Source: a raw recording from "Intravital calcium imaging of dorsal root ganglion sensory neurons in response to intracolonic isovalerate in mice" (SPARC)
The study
The authors image the exposed L6 dorsal root ganglion of isoflurane-anaesthetised, spine-stabilised NaV1.8-GCaMP6s mice. They test whether isovalerate (200 μM), given into the colon through a rectal catheter, changes sensory neuron activity, and whether serotonin signalling is involved. A separate group gets alosetron, a 5-HT3 receptor antagonist, 10 minutes before isovalerate.

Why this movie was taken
It is one raw recording of many, from 16 female and 22 male mice, made to compare baseline and isovalerate periods with and without alosetron. This mouse is in the alosetron plus isovalerate group. Grey is GCaMP6s in NaV1.8 neurons, brighter when calcium rises. Single confocal view, 1.66 µm per pixel (about 850 µm across); 370 frames, about 1 per second, 0 to about 375 s. Lightly smoothed, gamma 0.7, one contrast for the whole movie, set separately from other movies, so brightness cannot be compared between them. Movement is not corrected. Enema time and the protocol step covered (baseline or a drug period) are not recorded. The movie was not chosen for what it shows and may be uneventful.

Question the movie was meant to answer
Does the calcium signal of individual neurons change during the recording, and if so in which cells, when and for how long?

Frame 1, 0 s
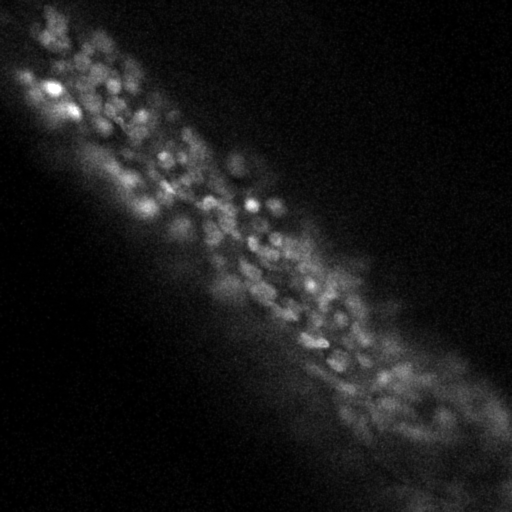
The L6 dorsal root ganglion holds the cell bodies of sensory neurons, each sending one axon branch to the periphery and another to the spinal cord; a minority innervate the distal colon. NaV1.8 restricts GCaMP6s mainly to nociceptors and related small and medium neurons, and the packed round somata here, roughly 20–30 µm across, fit that population. Satellite glia, vessels and non-expressing neurons probably occupy the dark gaps. When a colonic ending fires, spikes invade the soma and open voltage-gated calcium channels, so GCaMP6s brightens within a second or so and fades over several as calcium is cleared.

Isovalerate, a bacterial branched-chain fatty acid, is known to stimulate enterochromaffin cells, whose serotonin can excite afferents through 5-HT3 receptors. Alosetron blocks those receptors, testing whether the response depends on that route; this recording's place in the protocol is unknown.

Most neurons now show dim, fairly even signal, consistent with low resting calcium. A few stand out, notably two near one end of the ganglion and a compact soma along the opposite margin. One frame cannot separate firing from high resting calcium, strong GCaMP6s expression or better focus; only rises and falls against neighbours will show activity.

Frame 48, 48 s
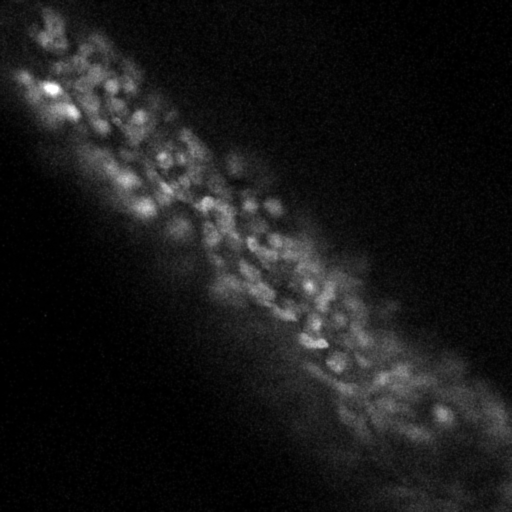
A few sensory neurons are firing intermittently, while most of the ganglion stays at resting calcium. The compact soma on the margin, bright at the start, decays by 8–12 s and then fires again and again, peaking near 16, 24, 35 and 43 s, the 35 s peak as high as at the start. Its immediate neighbour shows no matching rises, so these are probably repeated spike bursts, each cleared by pumps and mitochondria, rather than focus or movement. Its initial brightness was therefore activity, not strong expression.

Other cells take turns: an outlying soma flashes near 9 s, one in mid-ganglion peaks near 30 s and is recovering by 35–40 s, and a larger soma toward the far end is clearly brighter at 48 s. A cell beside the bright elongated pair fluctuates too. The two brightest cells show no bursts, favouring high expression or sustained calcium, though the brighter one is at the display ceiling, which would hide further rises.

This scattered timing suggests ongoing or spontaneous firing, perhaps from surgery or input from various organs, rather than a shared colonic stimulus; target organs and any alosetron effect cannot be told here.

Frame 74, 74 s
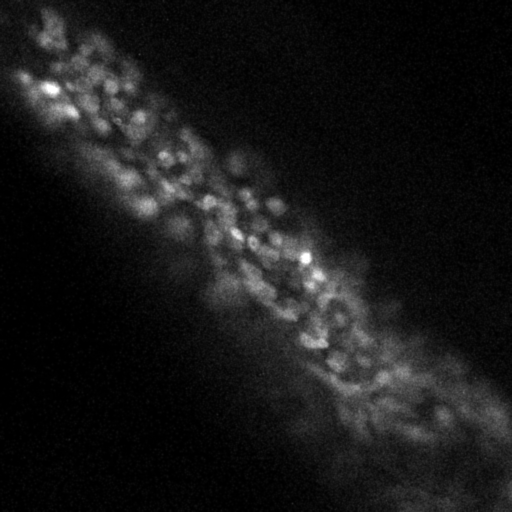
Sensory neurons fire in brief, separate episodes until about 69 s; then about ten cells, mostly from mid-ganglion toward the far end, start to brighten within roughly 5 s. The larger far-end soma and the cell beside the elongated pair, both raised at 48 s, have dimmed by 52 s, so each held its calcium load only briefly. Another far-end cell peaks at 51 s and is gone by 57 s. One of the two neighbouring somata on the outer margin peaks near 61 s and fades by 70 s while its partner stays steady, favouring a spike burst in that cell.

In the new group, a small soma at rest since the start rises first, from about 69–70 s. An elongated cell follows at about 72 s and a compact soma at 73 s, which by 74 s rivals the persistently bright cell near the opposite end. A small cell beside the outer-margin soma also lights at 74 s.

Before this, about five cells per 10 s began to fire, so near-synchronous onset suggests a shared input or local trigger. The quiet tissue among these cells keeps its sharpness, so a depth shift is an unlikely main cause, though a neighbour's nucleus showing at 74 s means slight movement may affect the faintest ones. Nothing here identifies the trigger.

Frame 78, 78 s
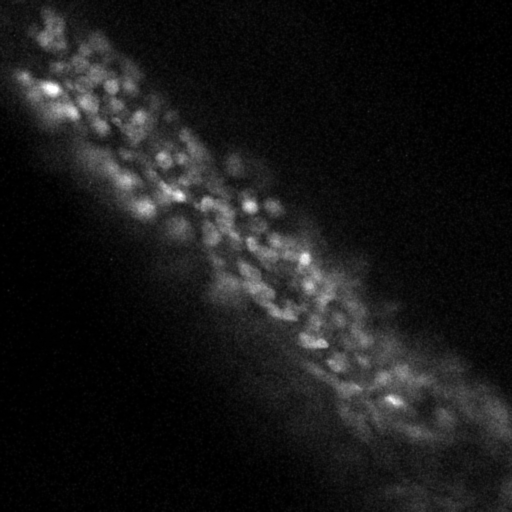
Recruitment is still spreading: as the first mid-ganglion cells clear their calcium, neurons elsewhere start to fire, so about 17 cells have begun strong transients within some 10 s. The brightest soma stays high until 77 s and fades in place by 78 s as its neighbours hold steady. This argues that calcium, not a new focal plane, made it bright; several seconds at high signal probably means a train of spikes.

The elongated soma nearby loses most of its brightness by 76 s. The small cell beside the outer-margin soma fades stepwise over about 4 s, also a calcium-like decay. A neighbour that showed a dark centre at 74 s (probably the nucleus, which GCaMP6s largely avoids) loses it at 75 s, so the ganglion is moving slightly in depth, and single-frame brightenings around then are less certain.

A soma toward the persistently bright end rises at 75–76 s, then one of the outer-margin group and a far-end cell at 77 s, all still raised at 78 s. These cells are scattered over nearly half a millimetre and start seconds apart, which fits a shared trigger with variable delays, or an activity wave, better than chance overlap of independent afferents. Whether the trigger lies in a peripheral organ or in the ganglion itself cannot be told here.

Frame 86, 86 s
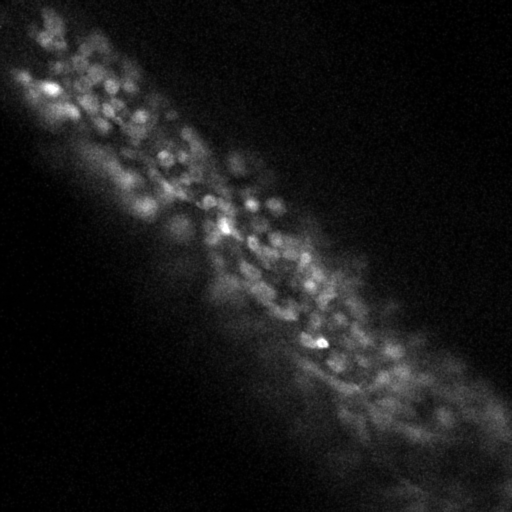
The neurons active at 78 s clear their calcium over several seconds while a further set fires in their place, so activity remains far denser than before 69 s. The far-end cell fades from 79 s and nears rest by about 84 s. The mid-ganglion soma raised since 76 s is below half its peak rise by 81 s, so both episodes are short, as expected for brief spike bursts.

A small soma near the persistently bright end then jumps at 82 s to several times its resting signal, peaks at 83 s and is falling by 85 s. A mid-ganglion neuron starts to brighten at 83 s, peaks at 85 s and is slightly dimmer by 86 s. Another, one of a touching pair, rises at 84–85 s and stays high while its partner barely changes, so calcium entry in that one cell is the likeliest cause. The elongated cell that fired at 73 s flashes again at 84 s.

A fainter soma beyond this pair emerges at 83–84 s and dims again by 86 s in place, which fits a small transient better than a lasting change of depth. Onsets are staggered, so the cells are not locked together, but their number is several times the earlier rate and suggests a common drive raising excitability, with each neuron firing at its own moment.

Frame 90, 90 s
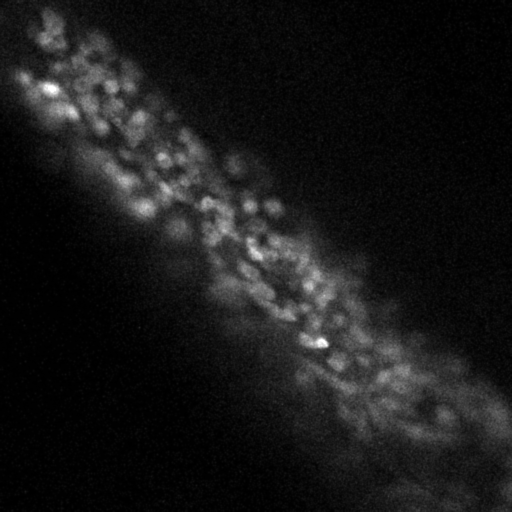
The mid-ganglion neuron that peaked at 85 s is now clearing its calcium, fading step by step until it nearly matches its neighbours at 90 s. This gradual decline, while adjacent somata keep similar brightness, fits a finished spike burst followed by calcium removal and slow GCaMP6s decay better than sudden loss of focus. An outer-margin soma dims faster, mostly between 86 and 87 s, probably after a smaller calcium load.

The bright member of the touching pair is still well above its partner at 90 s, only slightly past its highest level. Five seconds at high signal suggests repeated spikes or slower clearance in that cell. At 90 s another small mid-ganglion soma rises about threefold within one frame, beside a neighbour that changes little, so a new burst is likely. The faint soma beyond the pair brightens again at 90 s in the same place as at 83–84 s, so a second small burst is likelier than a depth shift. Most of the ganglion remains at rest, but new bursts still begin more often than before 69 s, so the raised activity has not yet ended.

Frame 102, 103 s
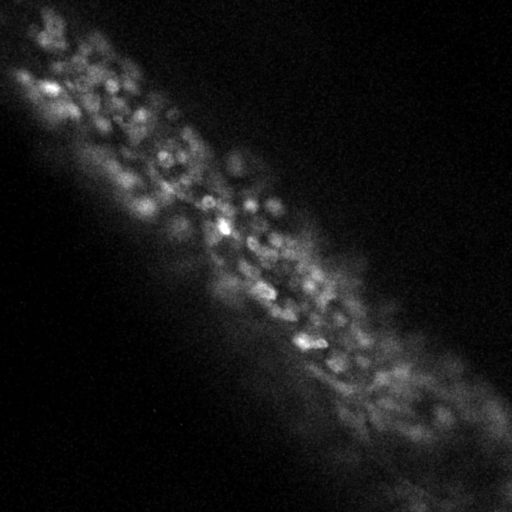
Sensory neurons keep firing one after another, and the touching pair now shows that even cells in contact act separately. The member bright since 85 s clears most of its calcium by 95 s; its partner, steady until then, jumps at 101 s and is already dimmer at 103 s. In other work, injured or inflamed ganglia show neighbouring neurons firing together through glial gap junctions; this pair fires about 16 s apart, giving no sign of such coupling here.

The small soma that lit at 90 s fades by about 96 s, supporting a brief burst. A neuron just beyond the pair jumps at 91 s, stays high until 95 s, is still about twofold raised at 99 s and nears rest only by 103 s, so it probably fired a longer train. Cells toward the opposite margin rise modestly around 95–99 s, then fade.

A mid-ganglion soma flares at 101 s and is still very bright at 103 s; it lies where the 85 s burst occurred, so the same neuron is firing again after about 17 s. A larger soma also brightens at 103 s. New bursts become rarer from about 100 s, so the dense firing that began near 69 s is subsiding toward the earlier sparse pattern.

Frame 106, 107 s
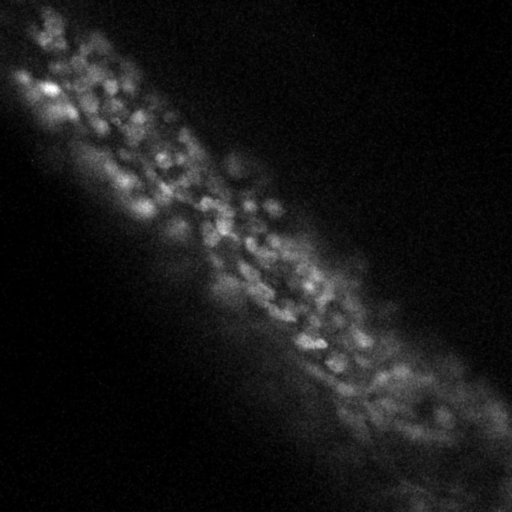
The two mid-ganglion neurons caught mid-burst at 103 s are now clearing their calcium, confirming both as transients. The brightest soma fades in place from 104 s and by 107 s is close to its neighbours, though still nearly twice its own resting level. It had been high since 101 s, so this was probably a short spike train followed by calcium extrusion, with GCaMP6s's slow unbinding stretching the decay. The larger soma drops fastest between 103 and 104 s, probably after a smaller load. In the bright elongated pair, the member that jumped at 101 s has lost about half its excess by 105 s and most of it by 107 s, while the cell touching it holds steady.

As these recover, a neuron just beyond the pair rises at 105 s, stays high at 106 s and starts to dim by 107 s, another brief, separate episode. A ring-shaped soma loses its dark nuclear centre at 104 s, so the focal depth still shifts slightly, but steady neighbours make that a poor explanation for these fades. Firing is again sparse and staggered, without wider recruitment.

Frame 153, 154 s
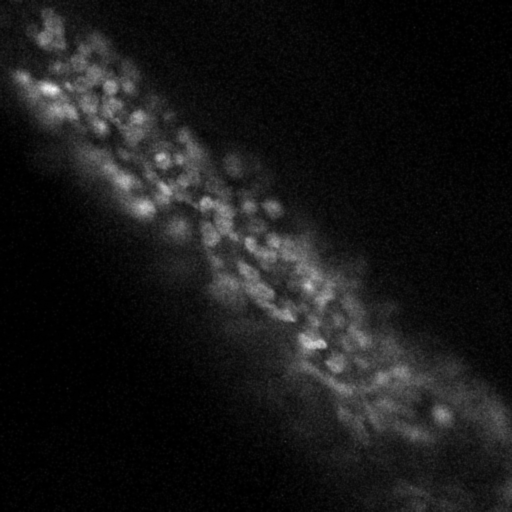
Several sensory neurons are now firing in repeated episodes, while the rest of the ganglion stays near rest. The strongest belongs to a small soma near the persistently bright end: it jumps at 147 s, reaches several times its resting signal at about 149 s and recovers by 154 s, matching in place and size its burst at 83 s. One of the two neighbouring outer-margin somata peaks near 112 s, rests from about 122 to 138 s, peaks again near 144 s and is back to rest by 154 s. Its partner shows no such swings, so neither focus nor a tissue-wide disturbance explains it well; it is the marginal cell that has burst repeatedly since the start.

Between its episodes a mid-ganglion soma is high at 123–124 s and recovered by 130 s. A blurrier, probably deeper cell rises from about 126 s, peaks near 134 s and fades over the next 8 s, a slower event that suggests prolonged firing. The small mid-ganglion soma that first fired at about 70 s, after a silent start, still flickers every several seconds, so its change of state has outlasted the surge. At 154 s a large far-end soma stands well above its surroundings; its decay is not yet seen. Onsets are again scattered, with no sign of shared drive in this interval.

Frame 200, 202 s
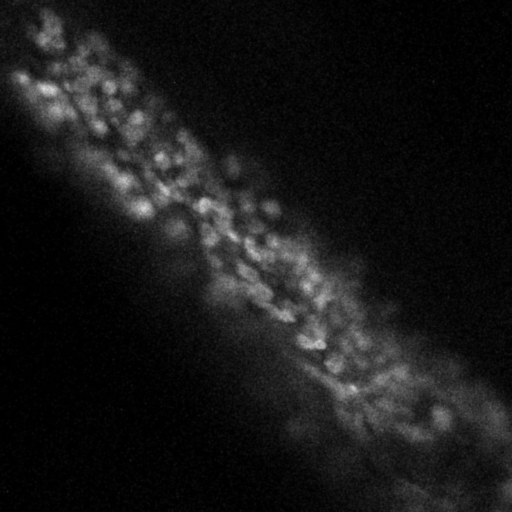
The ganglion passes through a quiet spell, then a second group of neurons fires nearly together. The large far-end soma has lost its calcium signal by 163 s, confirming a transient. Few cells fire between about 160 and 190 s; a cell along the mid-ganglion margin brightens near 180 s, and around 185 s the recurrent mid-ganglion and outer-margin somata are both bright, returning to or near baseline by about 194–197 s.

From about 191 s, more than a dozen cells begin transients within some 10 s, about four times the preceding rate. The narrow, elongated cell leads at about 194 s, the compact soma that was brightest at 75 s follows at 196 s, and others join until 202 s, including the small spot on the strand-like bundle. About nine of them also took part in the surge at 69–78 s, and several of these barely fired in between. The elongated cell is about 13 by 27 µm, so it is probably a compressed soma rather than a neurite, and it peaks twice, at 195 and 199–200 s. The large far-end soma also rises again at about 194 s.

Repeated recruitment of the same neurons favours a shared trigger, such as one organ, nerve branch or local vessel, over chance. Slight tissue movement near 193–196 s could accompany or provoke it. Most neurons remain steady.

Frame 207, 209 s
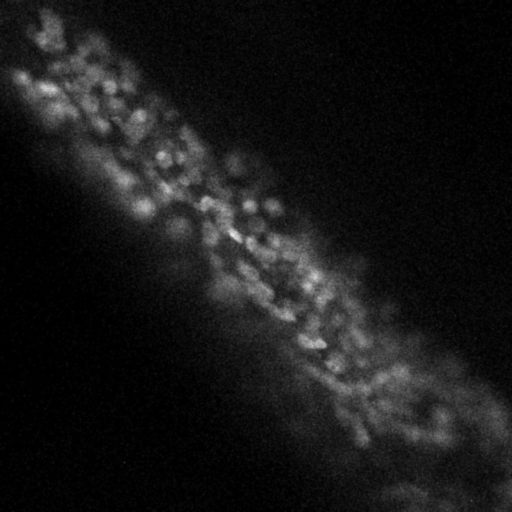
The surge that began near 191 s is subsiding, with its last members clearing and separate neurons taking turns. The large far-end soma finishes clearing its calcium, and the small spot on the strand-like bundle falls over about 3 s after its 202 s peak. It fired in the same place near 77 and 83 s, so a calcium transient is likelier than a momentary focus change.

A soma along the mid-ganglion margin brightens at 203–204 s and fades by 207 s. One of the outer-margin somata rises at 205 s, peaks at 207 s and is slowly dimming by 209 s, while its partner holds steady, which favours a spike burst over movement.

At 208 s the narrow, elongated cell jumps within about a second and remains bright at 209 s, its third burst since 194 s; its immediate neighbours barely change, so firing within this cell looks likelier than glia-mediated spread. The narrow far-end profile also brightens at 207 s, in the place where it fired near 51 and 124 s. Outlines there shift a little, but a repeat at similar size makes depth change a weak explanation. Onsets are more scattered now, as after the first surge.

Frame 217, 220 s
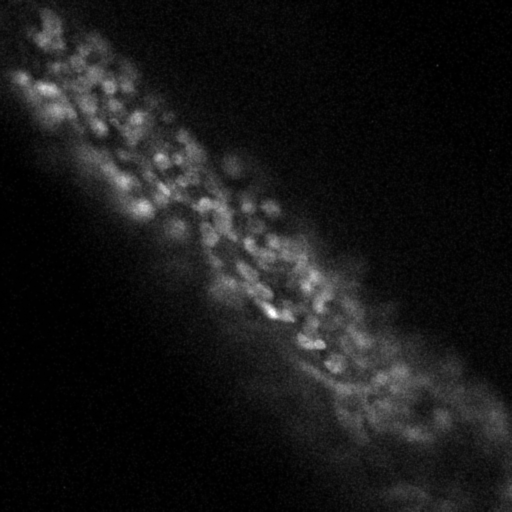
The ganglion is mostly at rest over these 11 seconds, with single neurons still firing in turn. The narrow, elongated cell that lit at 208 s loses about two-thirds of its rise by 211 s and is near rest by 213 s, a decay similar to other short bursts here, so pumps and buffers have probably cleared a modest calcium load.

One of the two neighbouring outer-margin somata dims by 211 s, brightens modestly at 214–215 s and fades again by 217 s while its partner holds nearly steady. This supports the earlier view that it bursts repeatedly.

At 218–220 s an elongated cell along the opposite margin, inconspicuous at 217 s, becomes the brightest in the ganglion. The cell touching it changes little, so a spike burst is likely, pending its decay. The narrow far-end profile fades in place over several seconds; its outline also blurs, so depth change may add to the drop. Nothing suggests a shared drive in this interval.

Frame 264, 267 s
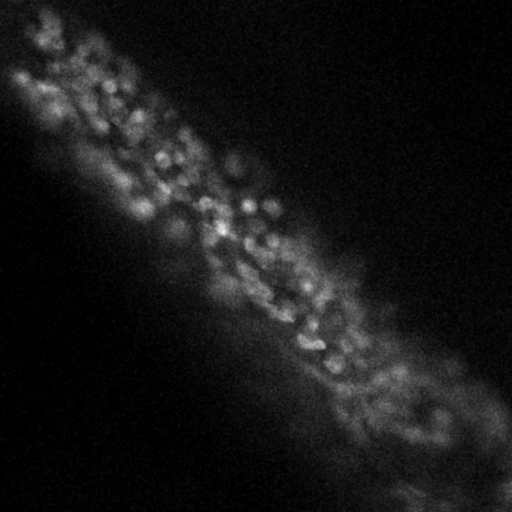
The recurrent mid-ganglion neuron and the outer-margin burster are bright together twice, while most of the ganglion stays at rest. At 228 s the mid-ganglion soma becomes very bright and is near baseline by 234–236 s. The outer-margin soma peaks just before, at about 225 s, and again near 232 s, resting by about 240 s. Both are raised again at 267 s, with the outer-margin partner little changed. Each has fired repeatedly, the mid-ganglion cell also near 30, 85, 102 and 185 s. The outer-margin cell is well above rest nearly half the time, so overlaps are expected by chance and do not show a shared input.

The elongated cell bright at 220 s peaks a second time near 225 s, is lower at 228 s and nears rest by 236 s. A soma beside the persistently bright elongated pair, nearly quiet for almost four minutes, begins to rise at about 233 s, steps to more than twice its resting level by 239 s, climbs again from 245 s to about fivefold at 251 s and approaches rest only by 265 s. Such a stepwise episode of about 25 s probably reflects an accelerating or repeated spike train. The pair beside it barely changes, so there is no sign of spread to neighbours or of wider recruitment.

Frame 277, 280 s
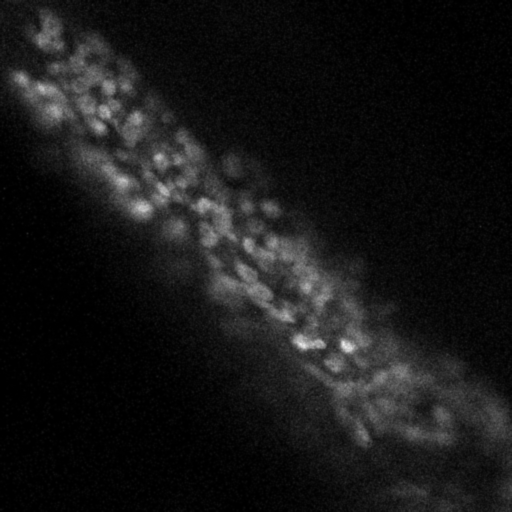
The two neurons that lit together at 267 s shed their calcium at somewhat different speeds. The mid-ganglion soma peaks at 266 s, falls quickly to near its neighbours' level by 269 s and reaches rest by about 272 s. The outer-margin cell peaks at 268 s, fades stepwise and is at or near rest by about 276 s. Their half-decays are only about 2 and 3–4 s, so a slightly longer spike train in the outer-margin cell is enough to explain the difference. They do not pair again here.

As it recovers, the small soma near the persistently bright end rises at 276 s, peaks at 277 s at several times rest and is dimmer by 280 s. Its position and size match its bursts at 83 and 149 s, so one neuron repeats a nearly fixed event.

At 279–280 s one member of the bright elongated pair and a nearby but non-touching soma brighten within about 2 s, while the cell between them changes little. The nearby soma is the one that fired for some 25 s around 251 s. Common input or chance overlap could explain this. The narrow far-end profile also starts to brighten, where it fired at 51, 124 and 207 s, so a fourth burst is likelier than a focus shift. Their decay is not yet seen, and most neurons stay at rest.

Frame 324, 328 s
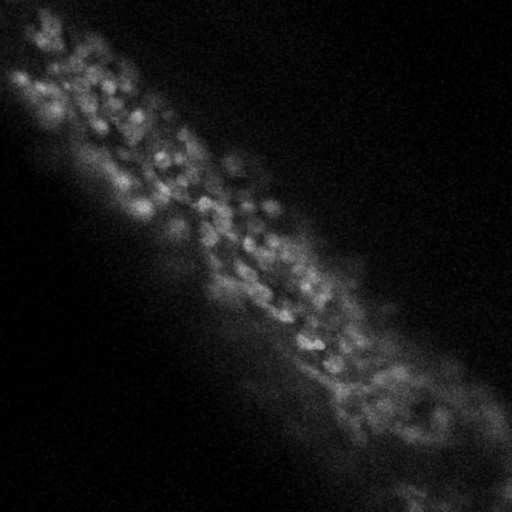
Two neurons burst repeatedly but out of step over this interval, while most of the ganglion stays at rest. The soma near the bright elongated pair is still high at 289 s, clears by 297 s, is intensely bright again at 305 s and has recovered by 312 s, so it is another recurrent burster. The pair member that lit with it at 280 s has dimmed by 289 s and does not join at 305 s, which weakens the idea of a common input.

The recurrent outer-margin burster is raised at 289 s, low at 297–305 s, bright at 312 s and back near baseline by 328 s, with its partner steady. The 289 s overlap with the other burster therefore looks like chance.

A far-end soma flashes at 320 s and is gone by 328 s, a short burst. The narrow far-end profile fades too, but its outline also changes, so depth shift may contribute. The ganglion is quiet by 328 s, with no sign of a lasting shared drive.

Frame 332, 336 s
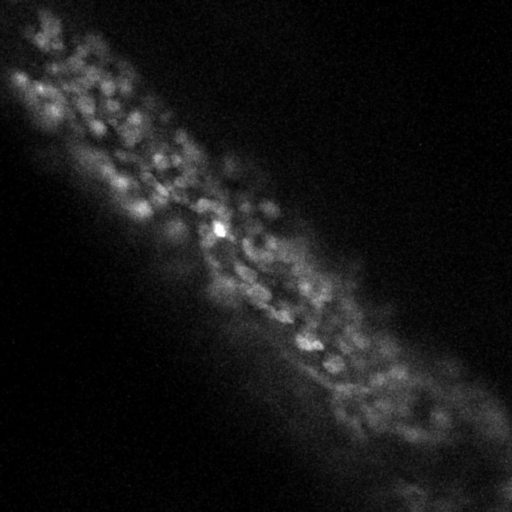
After about five more seconds of rest, the recurrent mid-ganglion neuron fires strongly while the cells around it stay quiet. Its soma is no brighter than its neighbours at 333 s, is intensely bright at 335 s and stays so at 336 s. Such a steep rise fits a dense spike train opening voltage-gated calcium channels faster than pumps can clear the calcium. The cells touching it change little, so neither focus nor glia-mediated spread explains it well; its decay is not yet seen.

Its position is that of the soma that fired near 30, 85, 102, 185, 228 and 266 s, so this is probably the seventh burst of one neuron, at irregular intervals of about 17–80 s. Both outer-margin somata hold steady, so the burster there does not join in, which further weakens the idea that the two share an input.

A ring with a dark centre sharpens gradually nearby from about 331 s. Its slow appearance suggests a small depth shift revealing a nucleus, or cells around a non-expressing gap, rather than calcium entry. Single-cell recruitment again gives no sign of a shared drive.

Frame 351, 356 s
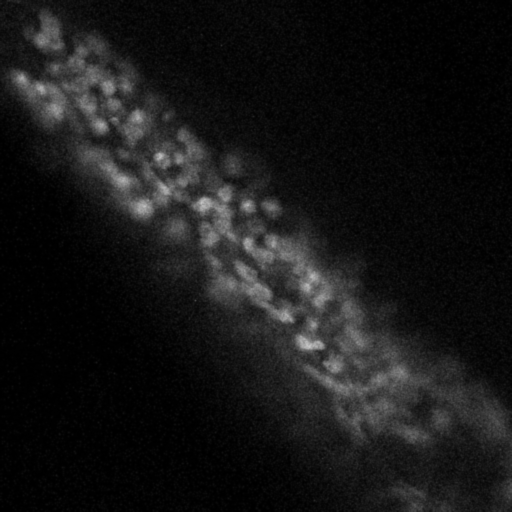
The mid-ganglion neuron that fired at 335 s sheds most of its calcium within about 3 s and nears its neighbours' level by 342 s, confirming a transient. Having been high for only a second or two, it probably fired a short, dense train, which its pumps and buffers then cleared quickly. Few cells stand out until about 346 s.

The recurrent outer-margin soma, at rest since about 325 s, then rises at 348 s, is clearly bright at 350 s, peaks at 352 s and is lower but still raised at 356 s. The partner beside it stays steady, so another spike burst is likelier than focus, and the rest of some 20 s before it shows that the cell's firing rate varies.

At 356 s a small soma between this cell and the mid-ganglion cluster flashes to well above its surroundings, and a cluster cell nearby is modestly brighter. Outlines have changed around them, and the dark-centred ring has become less distinct, so a depth shift may contribute. Recruitment remains sparse, with no sign of a shared drive.

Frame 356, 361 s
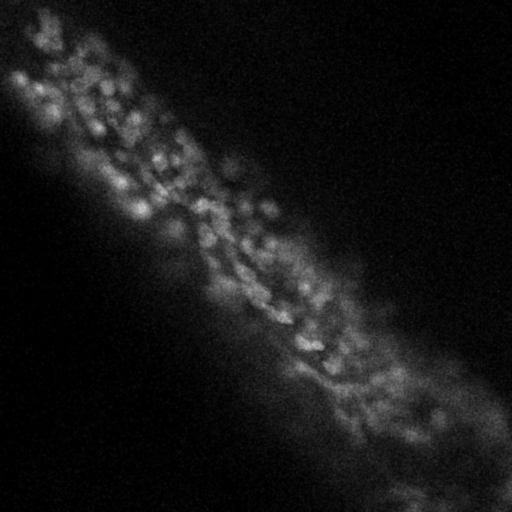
The outer-margin neuron active since about 348 s is now clearing its calcium. It dims stepwise from 357 s and by 361 s is close to the partner soma beside it, which holds nearly steady. This completes its transient: several seconds at high signal, then gradual decay, as expected when a spike burst stops.

The other small soma that flashed at 356 s is much weaker by 357 s and gone by 359 s. So brief an event, as nearby outlines move, leaves a momentary depth shift possible alongside firing.

The narrow, elongated cell beside the mid-ganglion cluster brightens at 357 s, is already weaker at 358 s and blends in by 359–360 s. It is soma-sized and fired in both earlier surges, but this time it takes only a small calcium load and the group that fired with it does not follow. From about 358–359 s the near end of a strand toward the far end brightens, with a diffuse glow around it. The same place has brightened about five times before, at intervals of some 54–76 s and to a similar level, so a recurrently firing neuron or fibre below the focal plane is likelier than refocusing. Most neurons remain at rest.

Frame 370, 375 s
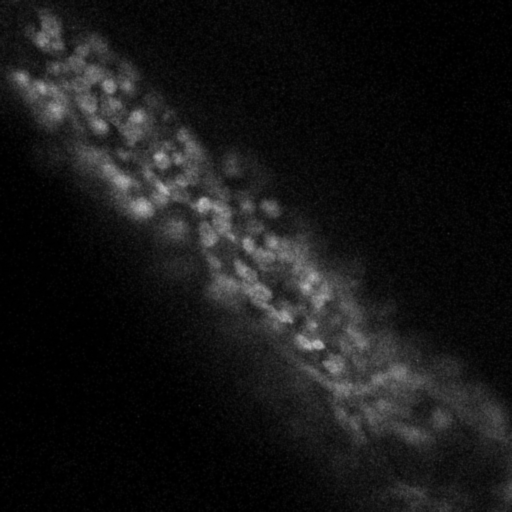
Single neurons keep firing in turn to the end of the recording. A far-end soma flares at 363–364 s and is nearly back to its resting level by 366–368 s, a brief burst. The small soma near the persistently bright end is then intensely bright at 366–367 s, down to its neighbours' level by about 370 s and nearly at rest by 374–375 s. This is at least its fourth burst of almost the same size, after 83, 149 and 277 s. Its brighter rim around a darker centre fits calcium-bound GCaMP6s in the cytoplasm around a nucleus, and the steady cell beside it argues against focus. One member of the bright elongated pair rises only slightly at 373 s, too little to be sure of a burst.

The strand end that brightened near 359 s fades by about 365 s, its glow with it, completing another of its recurrent transients.

Across the recording, individual neurons show transients of seconds, many repeatedly, and most cells never fire together. Two surges, near 69–100 s and 191–203 s, recruit overlapping sets of scattered neurons. With drug timing and target organs unknown, this cannot show what triggered them or whether alosetron suppressed a colonic response.

